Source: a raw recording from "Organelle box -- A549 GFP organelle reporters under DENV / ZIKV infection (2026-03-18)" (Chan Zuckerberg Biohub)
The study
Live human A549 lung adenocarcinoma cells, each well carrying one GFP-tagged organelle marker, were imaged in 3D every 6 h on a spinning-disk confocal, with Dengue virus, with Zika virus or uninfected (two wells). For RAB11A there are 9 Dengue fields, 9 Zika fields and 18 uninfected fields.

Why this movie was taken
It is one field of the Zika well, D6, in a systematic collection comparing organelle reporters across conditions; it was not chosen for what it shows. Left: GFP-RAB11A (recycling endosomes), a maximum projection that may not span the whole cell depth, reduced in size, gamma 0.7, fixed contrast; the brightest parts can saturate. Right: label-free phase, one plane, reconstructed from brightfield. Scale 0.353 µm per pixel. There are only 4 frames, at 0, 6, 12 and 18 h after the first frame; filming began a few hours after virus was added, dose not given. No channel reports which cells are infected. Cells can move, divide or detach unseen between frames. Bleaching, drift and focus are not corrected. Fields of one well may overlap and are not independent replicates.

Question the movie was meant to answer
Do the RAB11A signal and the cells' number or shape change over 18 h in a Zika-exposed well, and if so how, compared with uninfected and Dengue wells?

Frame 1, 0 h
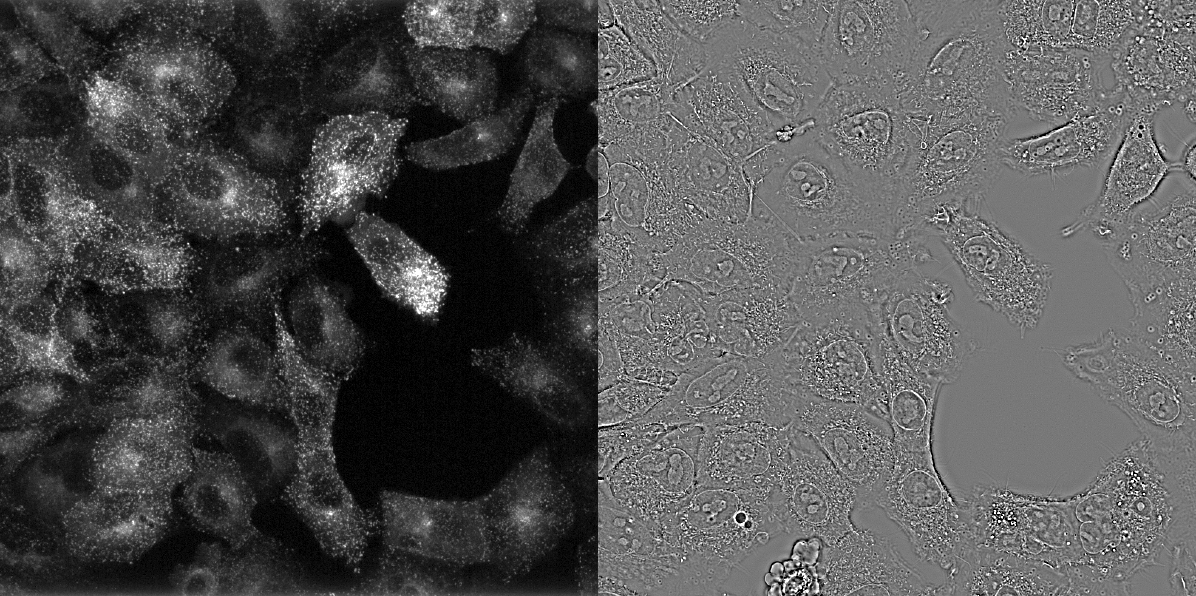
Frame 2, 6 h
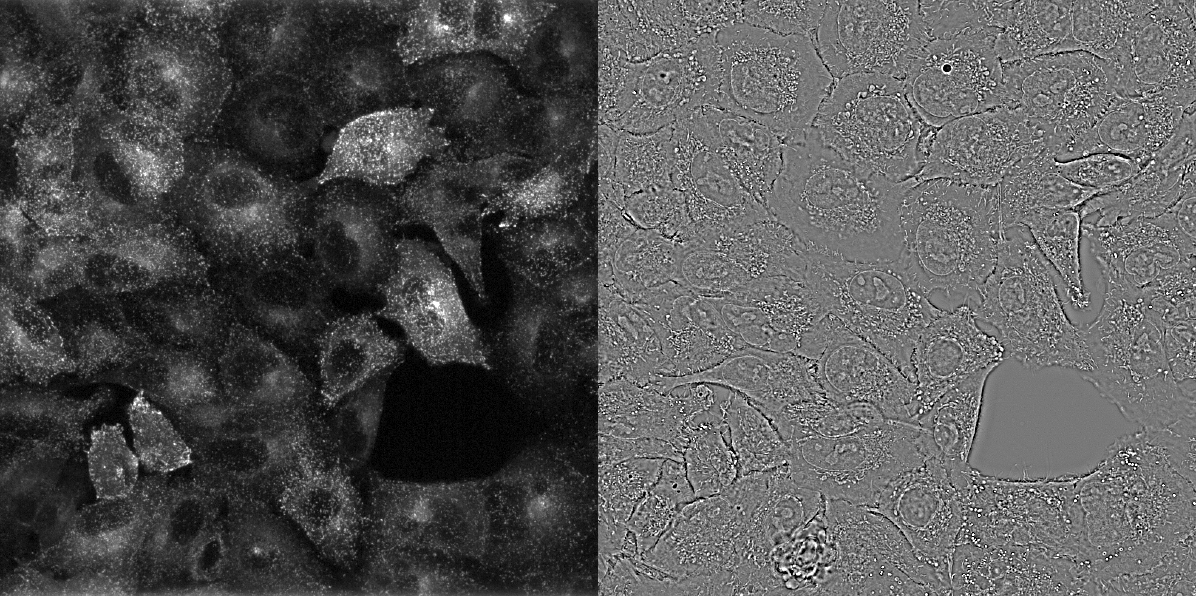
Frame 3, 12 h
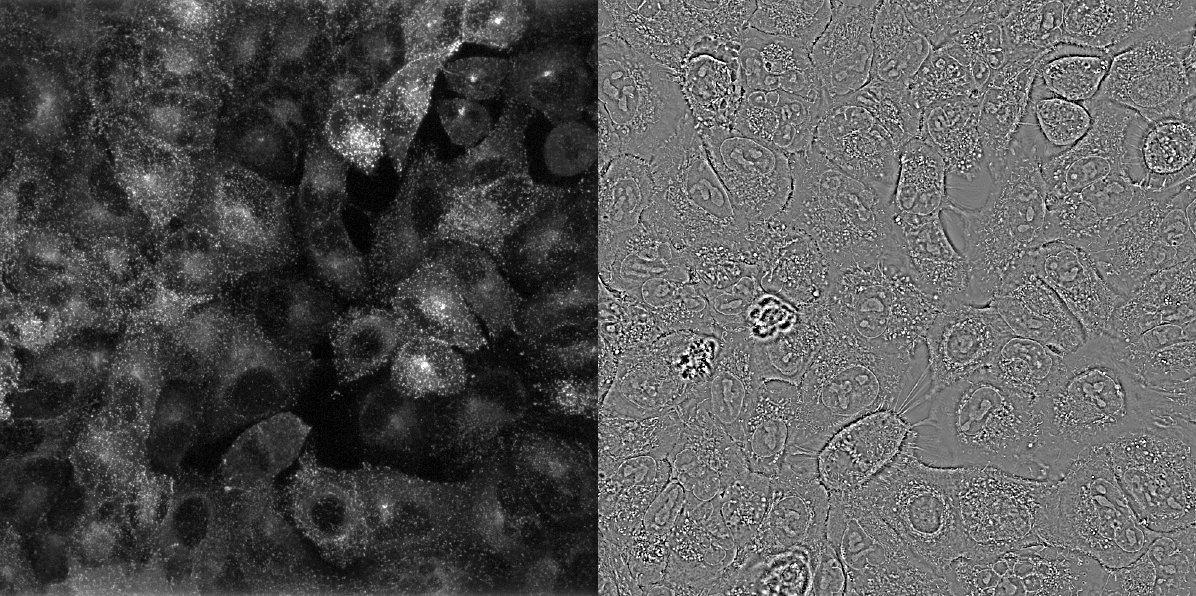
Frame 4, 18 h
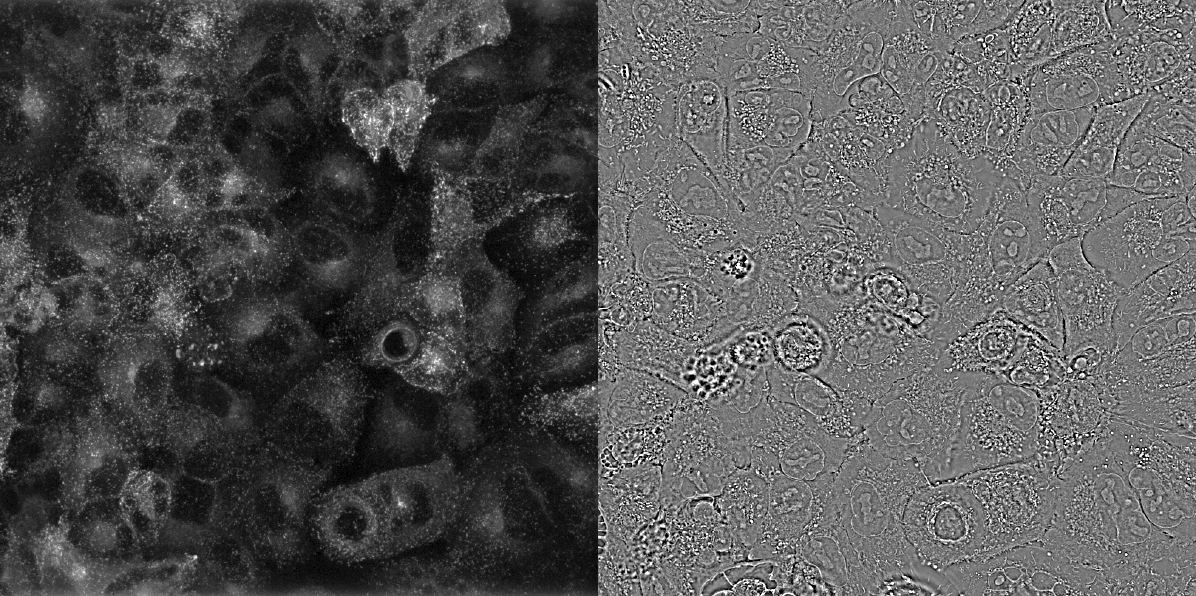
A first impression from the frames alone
RAB11A closes into a smooth, tight ring around a small round body. At 18 h RAB11A forms a continuous smooth ring, not separate puncta, around a dark round space about 8 µm across. Phase shows a round nucleus-like body inside contracted granular cytoplasm. At 12 h a cell with a larger, loosely ringed nucleus sat close by. Three explanations compete. A dying cell's endosomes may collapse onto its shrunken nucleus. A neighbour's recycling membrane may wrap an engulfed cell or corpse. The space may be a large vacuole, since Zika-induced vacuolation is reported in other cell types. The ring's continuity and the faint partial fill inside do not fit an ordinary juxtanuclear hub.

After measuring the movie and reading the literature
Recycling-endosome ring is probably a small nucleus's rim
One cell in a Zika-exposed well has an unusually sharp RAB11A ring that follows the outline of what looks like its own small nucleus; weaker rims around a few nuclei in uninfected wells suggest an extreme form of something ordinary, but its cause was not tested.

What could not be tested comes first. No z-stack, DNA stain, membrane stain or later frame is available, so neither a closed shell, nor the nature of the round body, nor the cell's fate is established.

What is seen is one cell, at 18 h, with an unsaturated RAB11A ring around a round body that phase shows as textured. The ring lies a median 0.62 µm outside the phase outline and within 1.06 µm of it at 93% of angles. Contours traced at 300 random places usually agree less well (95th percentile 87%), though the best reached 100%, so this supports a match without proving it. The reported 8 µm is the dark space; the phase body is 10.8 µm and the ring 11.9 µm.

My reading is that this is RAB11A signal against the cell's own small, round nucleus. The boldest count concerns nuclei picked in phase at 18 h in six movies: 3 of 110 others show a rim above threshold, 2 of 56 uninfected, 1 of 34 Zika and 0 of 20 Dengue, against 0 of 120 random sites. They sit at much the same distance from the nuclear edge. So uninfected nuclei can have such rims, but few do.

Several results go against calling the target ordinary. It exceeds all 110 for continuity and contrast and is the thinnest rim measured, 0.79 against 0.88-1.32 µm. An early coarse measure made it equal to other rims; a finer trace did not: 2.36 against 1.43-2.31. Only smoothness is unexceptional, with 12 of 110 as even. The tight, partly filled form occurred in no other movie.

Compaction may explain the difference. A tall round nucleus leaves little cytoplasm above and below, so a maximum projection gives a black core and sharp edge, and overlapping cytoplasm could make the crescent. That is inference. A nearby cell at 12 h had a 13.1 µm nucleus. If it is the same cell, the nucleus shrank, consistent with early death or squeezing; 'closes' is not shown.

Engulfment remains possible: the double line and close neighbour fit, and a single phase plane cannot rule out a hidden second nucleus. A Zika effect is not supported. The two most continuous rims are in the Zika well, but that is 2 of 35 against 0 of 56, from one well with a cut-off chosen afterwards, and looser rims were commoner in uninfected cells (13 of 56 against 4 of 34).

The record has no paper. The nearest paper opened describes Rab11 beside the nucleus in coronavirus infection, with no thin nuclear ring in the passages read. What is left as new is one unusual-looking cell.

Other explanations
1. Dying cell with endosomes collapsed on a shrunken nucleus: a sub-case of the main explanation, about 35% overall. FOR: phase diameter 10.8 µm against 13.1 µm at 12 h if it is the same cell; only 7 of 110 other nuclei are as small or smaller; contracted granular cytoplasm. AGAINST: no blebs or fragments seen and internal texture kept. It is the last frame, so death is untested.
2. Engulfed cell or corpse in a RAB11A-lined vacuole: about 15%. FOR: double line, partial fill, close neighbour, and a ring stronger than every other nuclear rim. AGAINST: by eye no second, displaced nucleus is seen in that cytoplasm, but one phase plane cannot exclude it.
3. Virus-induced vacuole: about 5%. AGAINST: textured interior. Clear vacuoles in a DENV_4 cell look different and show no bright GFP outlines.
4. Zika-specific recruitment to the nuclear edge: about 5%. FOR: the two most continuous rims at 18 h are both in the Zika well (2 of 35 Zika nuclei, 0 of 56 uninfected). AGAINST: one Zika well, cut-off chosen after looking, too few to separate from chance, and looser rims are no commoner with Zika (4 of 34, 13 of 56 uninfected, 1 of 20 Dengue). Infection is unmarked.
5. Pure projection, saturation or splice artefact: about 5%. Unsaturated and present in phase as a body. Projection can sharpen the edge, merge layers into an apparent ring and make the crescent, so a closed shell is not established.

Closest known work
Nearest opened: PMC9124743 (passages only). Same: Rab11 next to the nucleus and rearranged by a virus. Differs: coronavirus IBV in Vero cells, fixed antibody staining, a juxtanuclear cloud, and no thin ring round a nucleus in the passages read.
PMC6500006 (opened, passages only): Zika envelope protein overlaps Rab11 structures 10-20 min after infection; entry stage, no late ring.
PMC12852427 (opened, passages only): Rab11 membranes with lamin B in mitotic condensates up to 2 µm; mitotic, peripheral and much smaller.
PMC10766649 and PMC5915449 (not opened, search openings only): flavivirus cytoskeletal change linked to SUN2, and the perinuclear Zika replication factory.
Left as new: at most one cell with an unusually thin, continuous RAB11A nuclear rim.

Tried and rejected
A circular ring detector put the target second of 96 candidates, but nearly all other hits were not rings; not used for rates.
The free-contour survey recovered the target, but many of its 930 contours are not nuclei, and its strict cut-off (0.8) was met by none, the target included; used for rank only.
It was replaced by nuclei picked in phase. Some of their GFP had been seen earlier, so the picking was not fully blind. Phase centres and outlines are approximate, so weak rims may be missed: the target and known 18 h rims were recovered, but the uninfected2_1 nucleus at (264,165) and the DENV_4 vacuolated cell were not among the ten most continuous.
Searches for Rab11 with nuclear envelope, apoptosis, entosis and Zika found no matching ring; weak evidence of absence.
A folder not opened here, other3, was in /data. A directory loop scanned it once; it was excluded afterwards and no conclusion uses it.

